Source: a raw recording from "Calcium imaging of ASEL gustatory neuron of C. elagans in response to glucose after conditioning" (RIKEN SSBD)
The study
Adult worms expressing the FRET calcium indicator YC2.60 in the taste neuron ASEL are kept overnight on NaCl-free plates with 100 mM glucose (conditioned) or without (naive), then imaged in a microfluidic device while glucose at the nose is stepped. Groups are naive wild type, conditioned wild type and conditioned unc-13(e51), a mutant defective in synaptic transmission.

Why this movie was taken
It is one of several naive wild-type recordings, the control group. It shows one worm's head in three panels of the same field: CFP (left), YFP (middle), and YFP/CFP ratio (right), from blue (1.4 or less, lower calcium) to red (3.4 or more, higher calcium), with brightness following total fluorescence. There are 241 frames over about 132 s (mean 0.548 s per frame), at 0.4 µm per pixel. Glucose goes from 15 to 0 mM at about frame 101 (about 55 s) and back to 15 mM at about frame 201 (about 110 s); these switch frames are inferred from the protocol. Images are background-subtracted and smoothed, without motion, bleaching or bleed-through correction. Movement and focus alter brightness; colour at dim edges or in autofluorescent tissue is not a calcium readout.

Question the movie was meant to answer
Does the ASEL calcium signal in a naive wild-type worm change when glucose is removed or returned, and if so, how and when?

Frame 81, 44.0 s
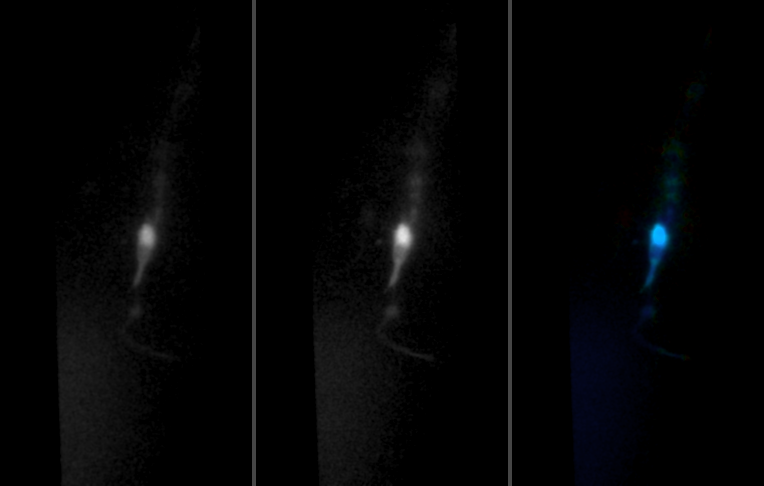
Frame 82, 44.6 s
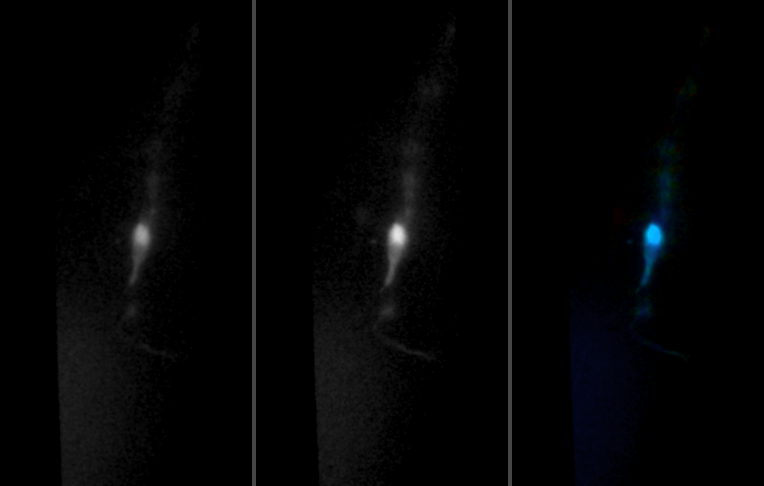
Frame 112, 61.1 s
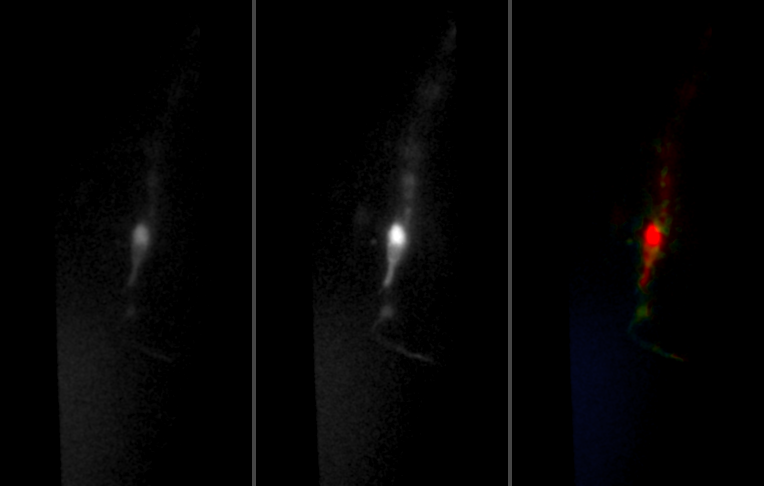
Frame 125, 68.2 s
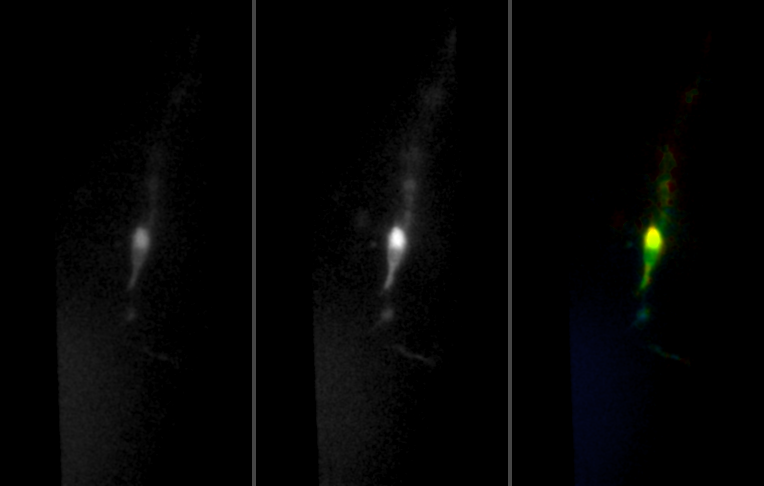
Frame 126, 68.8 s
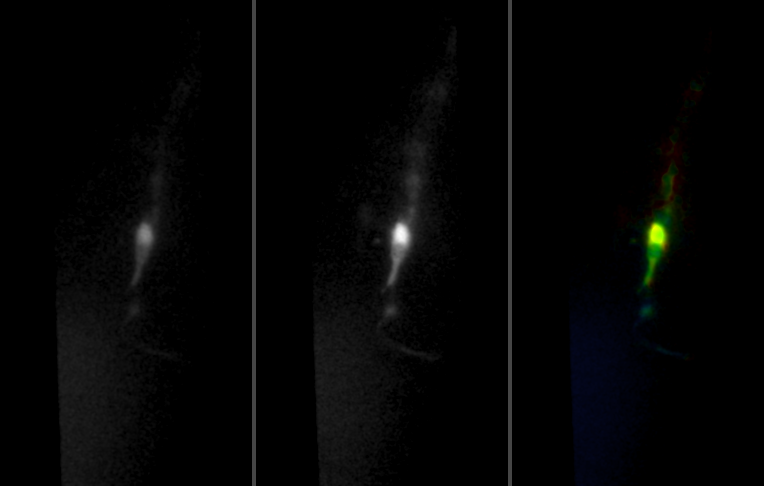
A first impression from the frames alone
Neurites on both sides of the soma lead it in the rise, and the tapered process also leads the fall. Seen: at about 56 s the far tapered process is already near the top of the scale while the soma is only mid-scale, and the band opposite is also ahead. The far process falls first after the peak. Inference: a lead on both sides argues against one calcium wave moving from the sensory end through the soma to the axon. It fits near-simultaneous depolarization with local channel entry, faster filling of thin compartments, or a soma slowed by its nucleus and larger volume. Which neurite is dendrite and which is axon is not proven here.

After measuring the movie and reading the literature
Thin nerve process brightens and fades before cell body
When glucose is taken away, calcium in this worm taste neuron starts rising in the cell body and its processes within the same half-second frame, but the thin tapered process climbs more than a second ahead of the bulky cell body and also fades first, while a lead on the opposite, out-of-focus side is not secure in this worm.

The first reader proposed that neurites on both sides of the ASEL soma lead it in the calcium rise, and that the tapered process also leads the fall. Two parts come out against this. After local background removal the bright part of the band opposite has no secure rise lead in this worm (0.11 frame, interval -0.36 to 2.31), and in the conditioned unc-13 worm neither process leads the rise. The tapered process of this worm does lead.

After undoing the display gamma, following the soma and scaling each region to its own baseline and peak, soma and most neurite regions leave baseline in the same frame, 102. What differs is speed: the far taper reaches half-rise about 2.5 frames, or 1.4 s, before the soma, and declines about five frames earlier. Tracing the moving process adaptively gives the same rise lead. The band falls early, but much of its early colour is a higher resting ratio in dim tissue; only its dim far end leads the rise.

Clipping does not explain the taper, because an unclipped soma edge agrees with the core. Background errors applied to dimmed soma traces do not produce a lead on both rise and fall. The colours were captured together. Blur from a single widefield plane should shrink such a lead; overlap with another cell is not excluded.

Counting this movie, a process leads the rise in 3 of 4 testable worms, all three naive, and by under a frame in naiveWT_7. A process falls first by threshold in 4 of 4, but fall-only fits are not significant in the other three. Two opened movies were untestable, and no conditioned wild type could be compared.

The simplest account is entry almost everywhere at once with a slower soma. It is inferred. A filter fitted to the rise alone predicts the fall better than no filter, but poorly (error 0.17 against 0.29 for the taper), and rise and fall need different time constants. My earlier close fit used both phases together. Soma rim and core do not differ. Geometry, stores, nucleus, extrusion and local channels remain inseparable. Axon and dendrite are assigned by shape only.

The likely source paper measures the cell body. The nearest opened result is faster dendritic than somatic calcium in cultured hippocampal neurons, and ASEL carries EGL-19 in dendrite, soma and axon. What remains is a small, known kind of effect in a new cell: a caution that soma traces may blur the process signal.

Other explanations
1. Background or ratio artefact in dim structures: about 0.1 for the taper (lead survives local background; synthetic offsets give no two-way lead); about 0.6 for the band's rise, whose lead is not secure after local background.
2. Clipping, motion or focus: about 0.05. Unclipped soma edge agrees, adaptive trace agrees.
3. Local differences in channels, extrusion or indicator state: about 0.25, can coexist with the best explanation. For: taper peak ratio 3.7-4.1 against 3.5; rise and fall need different time constants; EGL-19 is reported in ASEL dendrite, axon and soma. Not separable from geometry here.
4. Slow calcium wave from the sensory end through the soma to the far process: about 0.05. Against: the taper climbs before the soma and onset is common. For: the far end of the band leads. Half-second frames cannot see electrical spread, and polarity is inferred from shape (band running to the tapered tip probably dendrite; taper with hooked fibre probably axon).
5. Overlap from another labelled cell: about 0.05, not testable here.

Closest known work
Nearest: PMC9795003 (opened in passages). Cultured hippocampal neurons: depolarisation raises calcium first in dendrites, then submembrane, soma centre and nucleus, with dendrite-to-submembrane differences up to 1 s. Same principle and similar delay; differs in species, stimulus, dye and speed (30 Hz). Left as new: the same kind of lead in a process of ASEL in a living worm after glucose removal, in few worms.
PMC6401061 (opened in passages): ASEL, EGL-19 in dendrite, axon and soma, all-or-none depolarisation, calcium imaging of cilia and somata; salt, and no process-versus-soma timing in the passages read.
PMC10503759 (opened in passages): same experiment, cell body only.
PMC6664352 (opened): review; the passage returned did not address this lead.
PMC9142520 (opened in passages): ASER axonal release; no axon calcium timing in them.

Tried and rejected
Rejected for the taper: background offset, clipping, fixed-region drift. Weakened: the two-sided rise lead, after local background; a single-time-constant soma filter, after rise-only fitting; a nuclear lag inside the soma; a slow travelling wave. The hooked fibre is too dim to time: half-rise 102.8 raw, 106.5 after background. The glucose return and opening decline were only plotted. Searches in checks found no report of ASEL process-versus-soma calcium timing, but searched titles and abstracts only.

